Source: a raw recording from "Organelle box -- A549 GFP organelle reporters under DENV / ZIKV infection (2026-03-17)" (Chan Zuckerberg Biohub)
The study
Live human A549 lung adenocarcinoma cells, each well carrying one GFP-tagged organelle marker (NPM1, H2BC21, ACTB, SLC3A2 or G3BP1), were imaged in 3D every 6 h on a spinning-disk confocal. Conditions were Dengue virus, Zika virus and two uninfected replicate wells.

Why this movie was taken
It is one of 18 uninfected fields (wells A3 and B3) filmed with the ACTB marker, a reference for the infected wells C3 (Dengue) and D3 (Zika). This field is from well A3; nobody chose it for its content. Left: GFP-tagged ACTB, an actin cytoskeleton marker, as a maximum projection that may not span the whole cell depth, shown with gamma 0.7; bright parts can saturate. Right: label-free phase, one plane, reconstructed from brightfield. Scale 0.353 µm per pixel. There are only 5 frames, at 0, 6, 12, 18 and 24 h after the first; filming began a few hours after virus was added to the infected wells. Cells can move, divide or detach unseen between frames. Bleaching, drift and focus are uncorrected. No nuclear or infection marker is shown, and fields of one well may overlap.

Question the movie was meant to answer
How do cell shape, cell coverage and the GFP-ACTB signal behave over 24 h without virus, as a baseline for the infected wells?

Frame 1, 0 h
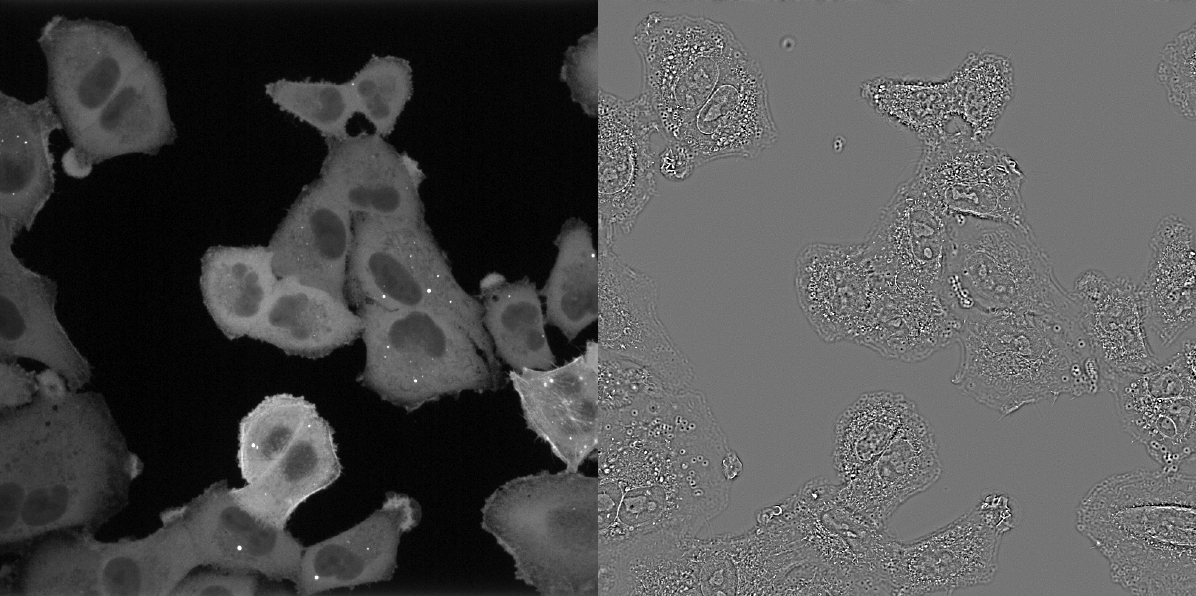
These A549 cells, a lung adenocarcinoma line of alveolar epithelial origin, keep beta-actin cycling between soluble monomers and filaments. In such cells generally, Arp2/3-branched networks push out lamellipodia and ruffles, while actomyosin bundles and cortex hold tension and support cell-cell contacts. GFP-ACTB reports both pools, so the even cytoplasmic haze here is probably mostly monomer and short filaments, and brighter edges and lines are actin-rich structures. Nuclei stand out as dark ovals or lobes because actin is kept low there, in other cells by exportin-6.

The uninfected cells are attached, well spread and sub-confluent, forming loose islands with much bare substrate to spread or divide into. Fine irregular fringes on free margins and a ruffled, actin-rich tip on one elongated cell suggest active protrusion. One bright pair shares a straight, actin-enriched border and has a strong cortex; they may be recent sisters, though no division was seen. Brightness differs greatly between neighbours, probably through unequal tagged-actin levels as well as cell thickness. Several cells carry bright puncta of unknown identity, perhaps actin aggregates or vesicle-associated actin.

The next 24 h will show how far growth, movement and actin remodelling alone change shape, coverage and signal, changes that must not be credited to Dengue or Zika.

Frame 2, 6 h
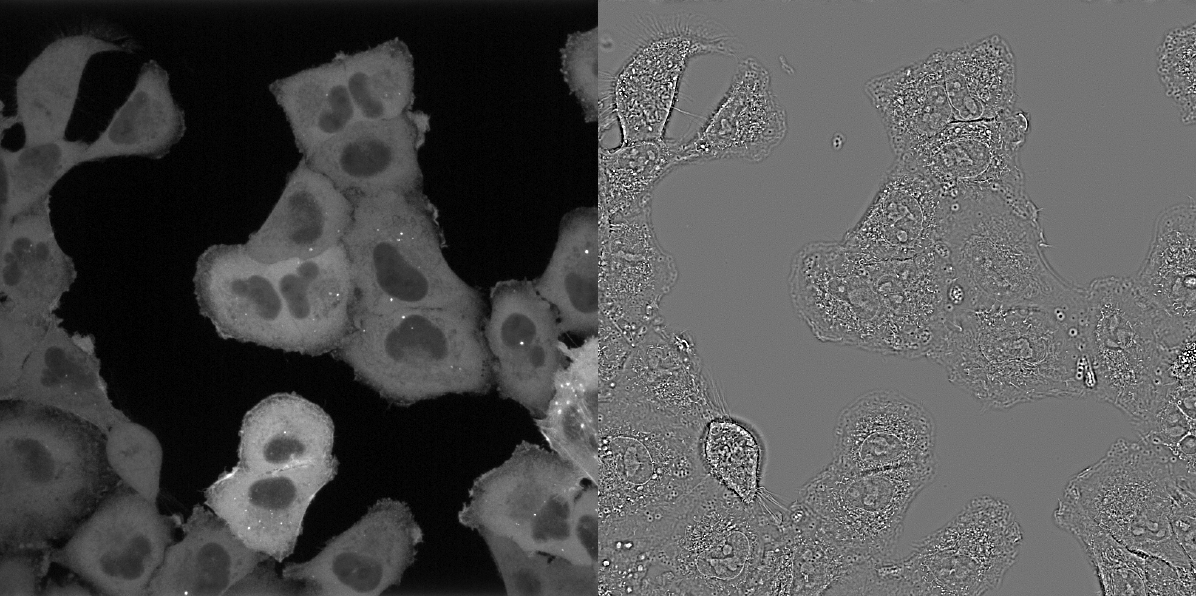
The uninfected cells are reshaping their islands, and two are very probably in mitosis. A teardrop-shaped cell at the edge of the left group has pulled in to a smooth, thick body tethered by fine fibres. Its GFP-ACTB haze fills the cell with no nuclear shadow except a dim bar about 7 µm long, probably chromosomes excluding actin after nuclear envelope breakdown, as at metaphase. A cell at the top left also lacks a nuclear shadow but holds two faint parallel bars 8 to 9 µm apart, with full cytoplasmic signal between them, which suggests chromosome sets separating in anaphase. Its fan of retraction fibres marks where its margin was recently attached; mitotic cells elsewhere dismantle focal adhesions yet stay tethered this way [PMC7423972]. Beside it, a gap crossed by a thin strand suggests that the earlier pair pulled apart.

Elsewhere, protrusion has closed the small hole in the upper island. The bright pair stays joined, but its border has turned and become less straight, and its cortical bundles are weaker, so that strong cortex was transient. Two nuclei in the central island now share cytoplasm with no visible border, perhaps one binucleate cell or a border low in actin.

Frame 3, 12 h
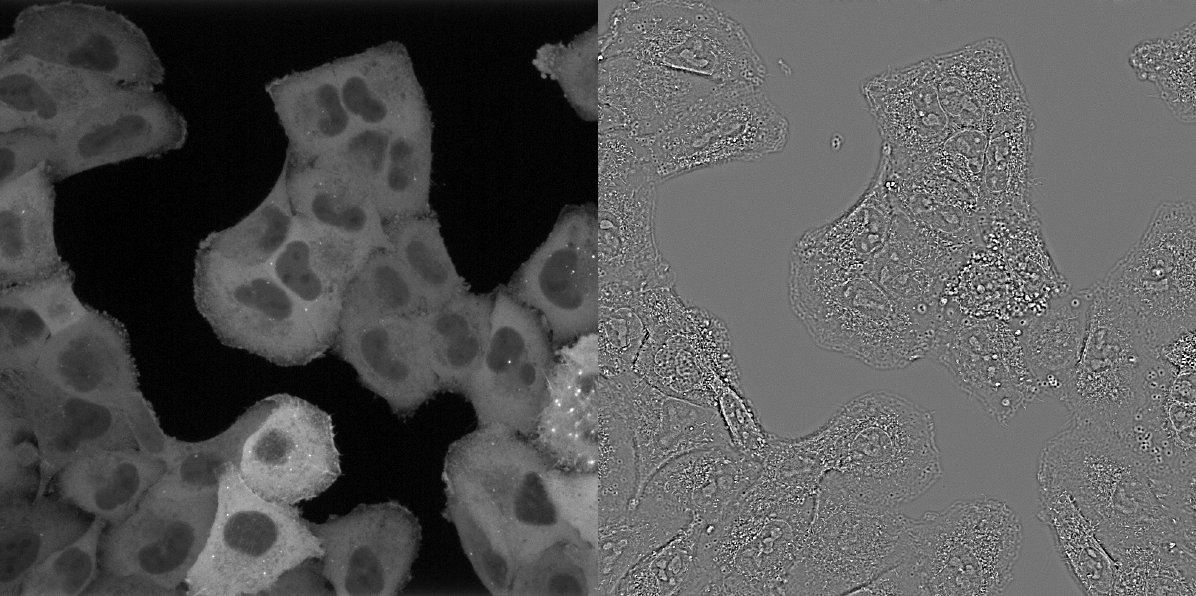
The uninfected cells are proliferating, and the islands are growing. Four single-nucleus cells in the central island appear to have divided: eight nuclei have become about twelve, with adjacent, mostly smaller nuclei where large ones lay. Rounding and cytokinesis probably fell between frames, and daughters have respread with low cortical actin. The top-left cell without a nuclear shadow is replaced by spread cells with clear nuclei, supporting mitosis and renewed exclusion of actin from rebuilt nuclei. Where the teardrop cell stood there is now a slender, still thick cell with one nuclear shadow, perhaps a daughter squeezed between neighbours; its sister is not identified.

The two nuclei in one cytoplasm still show no border, but some new daughters beside them show none either, so a binucleate cell and two cells with an actin-poor junction remain equally open. The bright pair has lost its actin-rich seam: the lower cell has spread and its nucleus, now larger and rounder, has moved about 15 µm away, while the upper cell stays almost in place with fine spikes on its free margin and a dimmer neighbour's lamella reaching around it. Spreading has also widened contact between the central island and the right-hand cells it already touched.

One central cell region is packed with refractile granules in phase but retains its GFP-ACTB haze, so vesicle accumulation or overlying debris is likelier than lysis.

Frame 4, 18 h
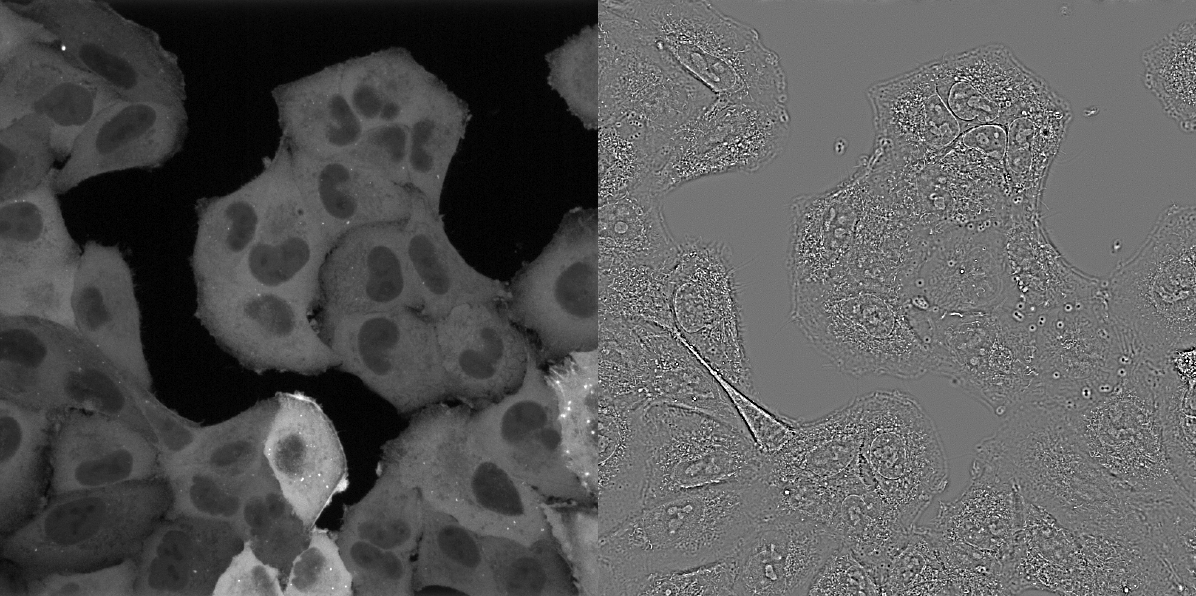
The uninfected cells have fused their two large islands into one connected sheet by division and spreading, covering about 74% of the field, up from 65% six hours earlier, while one cell reshapes its actin cortex. The lower bright cell probably divided: its single large nucleus is replaced, farther down, by two bright cells with smaller nuclei, consistent with daughters inheriting its high GFP-ACTB level. Mitosis itself fell between frames, and migration from outside the field remains possible.

Its former partner has narrowed from a rounded, spiky cell to a spindle. GFP-ACTB now concentrates in a smooth band along its free margin, with bright clumps at the tip and flank. Contractile actomyosin bundling is a likely cause, with crowding or partial retraction as alternatives.

Lamellae from the lower-right group now meet the underside of the central island, shrinking the gap, and a left-hand cell extends into bare substrate. The slender cell at the left group's edge has drawn out into a wedge with a long thin tail but keeps its nuclear shadow, so it survives and is probably being stretched or squeezed between spreading neighbours. Central cells show curved, partly overlapping borders but no strong actin seam.

The granule cluster has dispersed into scattered droplets while the cells there keep intact nuclear shadows and cytoplasmic haze, further weakening lysis and favouring overlying debris or released vesicles.

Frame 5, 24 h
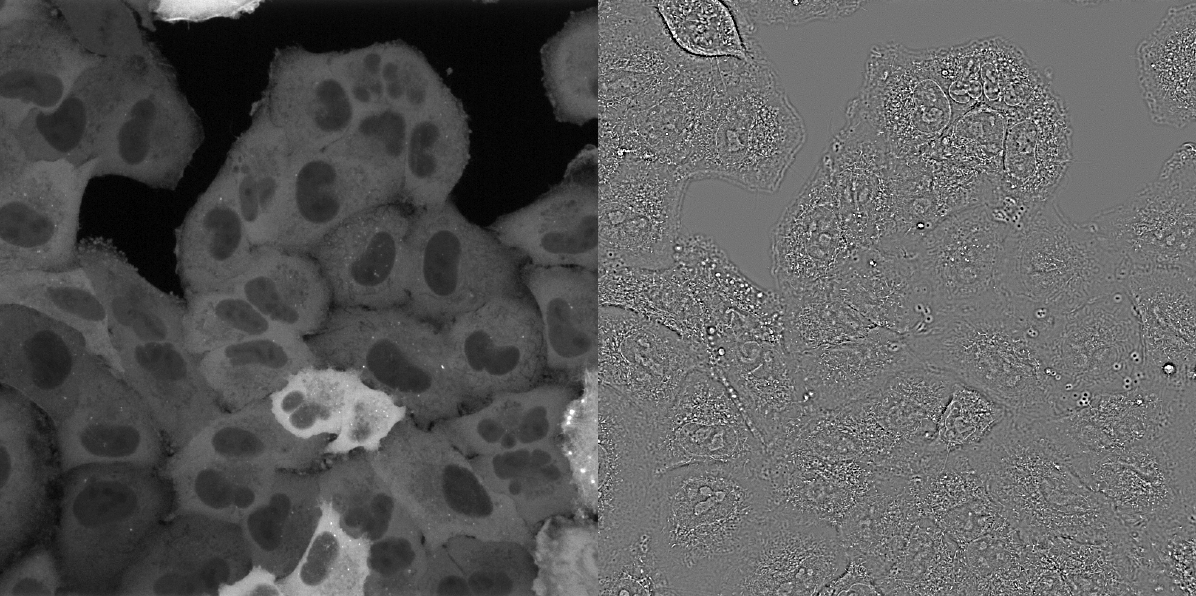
The uninfected cells have closed the remaining gaps into an almost continuous sheet, now about 86% of the field. The gap beneath the central island is filled by spread cells with low cortical GFP-ACTB, and bare substrate remains mainly toward the top and left. Thin dark clefts and overlapping edges mark where fronts meet, without strong actin seams, so coverage has outpaced any visible junctional actin build-up. Division continues: a thick cell at the top left lacks a nuclear shadow and carries a dim bar about 13 µm long, probably a metaphase plate excluding actin.

The bright spindle cell probably divided. Two adjoining bright cells now lie near its place, sharing a faint border, each with bright puncta and short spikes; together they hold about the same area and total GFP as the single cell did, as daughters should. Its smooth actin band is gone, as expected if that cortex was dismantled for rounding and cytokinesis, though neither was seen. One putative daughter has two unequal nuclear shadows, perhaps a lobed nucleus or a segregation error. The upper island now holds about six small shadows in two groups with a border between them in phase, perhaps new daughters whose nuclei are still lobed, so irregular nuclei occur here without virus.

Over 24 h, the baseline is growing coverage, transient cortical remodelling and lasting cell-to-cell differences in GFP-ACTB, without widespread rounding or loss.

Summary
Uninfected A549 cells recycle beta-actin between monomers and filaments: protrusive networks advance free margins, while actomyosin cortex holds tension and drives rounding and cytokinesis. At 0 h, loose islands of spread cells carried diffuse GFP-ACTB, dark nuclear shadows and fringed edges. By 6 h, protrusion had closed a small hole in the upper island, and two smooth, thick cells lacking nuclear shadows were very probably in mitosis: one held a single bar that excluded actin, as at metaphase, the other two parallel bars, as in anaphase. By 12 h, the central island had gone from eight nuclei to about twelve, suggesting four divisions. By 18 h, the two large islands had fused, and one bright cell had a smooth cortical actin band and clumps, absent from the two bright cells near its place at 24 h. Those two match it in combined area and total GFP, so they are probably its daughters. A thick cell with a plate-like bar at the top left at 24 h is probably another metaphase. Spreading, division and perhaps immigration had by then produced a nearly continuous sheet, without strong actin seams. Cytokinesis itself was never captured.

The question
The movie answers partly. Coverage is clearest: cells occupied about 49, 54, 65, 74 and 86% of the field at 0, 6, 12, 18 and 24 h, and two other uninfected fields rose from 44 to 95% (same well) and 50 to 86% (second well). Most cells stayed flat; smooth, thick cells without nuclear shadows were sparse (6 and 24 h) and look mitotic, and no widespread loss appeared. GFP-ACTB remained mainly diffuse, with transient cortical enrichment (strongest at 0 and 18 h) and large, lasting differences between cells. Median signal in covered areas fell about 9%, within the 6 to 12% falls of the other two uninfected fields, while total signal rose about 1.6-fold with coverage; bleaching, thickness and expression cannot be separated. Infected wells should therefore not be scored on isolated rounding, bright cortex, puncta or lobed nuclei alone; a rounded cell with a plate-like bar is more likely dividing than dying. Division rates and fates remain unresolved at 6 h intervals. Coverage gain depends on starting density, so a virus effect needs density-matched comparison across wells.

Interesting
1. Upper-island cells contain clustered, unequal nuclear shadows, about six small ones at 24 h where an 18 h cell had one main and one small shadow. A border in phase splits them into two groups, which favours new daughters with lobed nuclei; micronuclei or failed cytokinesis remain possible. Irregularity is clear, its cause uncertain. DNA, lamin and membrane labels with imaging every few minutes would distinguish these.

2. The bright cell at the right edge carries puncta in every frame, together with interior actin-rich lines at 0 and 6 h. Interior lines look sparser at 12 h, but spikes and marginal filaments remain, so conversion of stress fibres into puncta is not shown. Confidence in any change is low, since the cell is cut by the field edge and could have been replaced. The puncta could be actin aggregates or vesicle-associated actin; phalloidin, endosome markers and photobleaching recovery could test this.

3. High GFP-ACTB appears to persist through probable divisions, and the bright 24 h pair is compact beside well-spread neighbours. Recent division explains this most simply, because each daughter has about half the parent's area; another uninfected field contains a large, well-spread bright cell, so high tagged actin does not prevent spreading. A subtler effect is possible, with low confidence. Sorted expression levels, lineage tracking, a volume marker and untagged controls would test it.

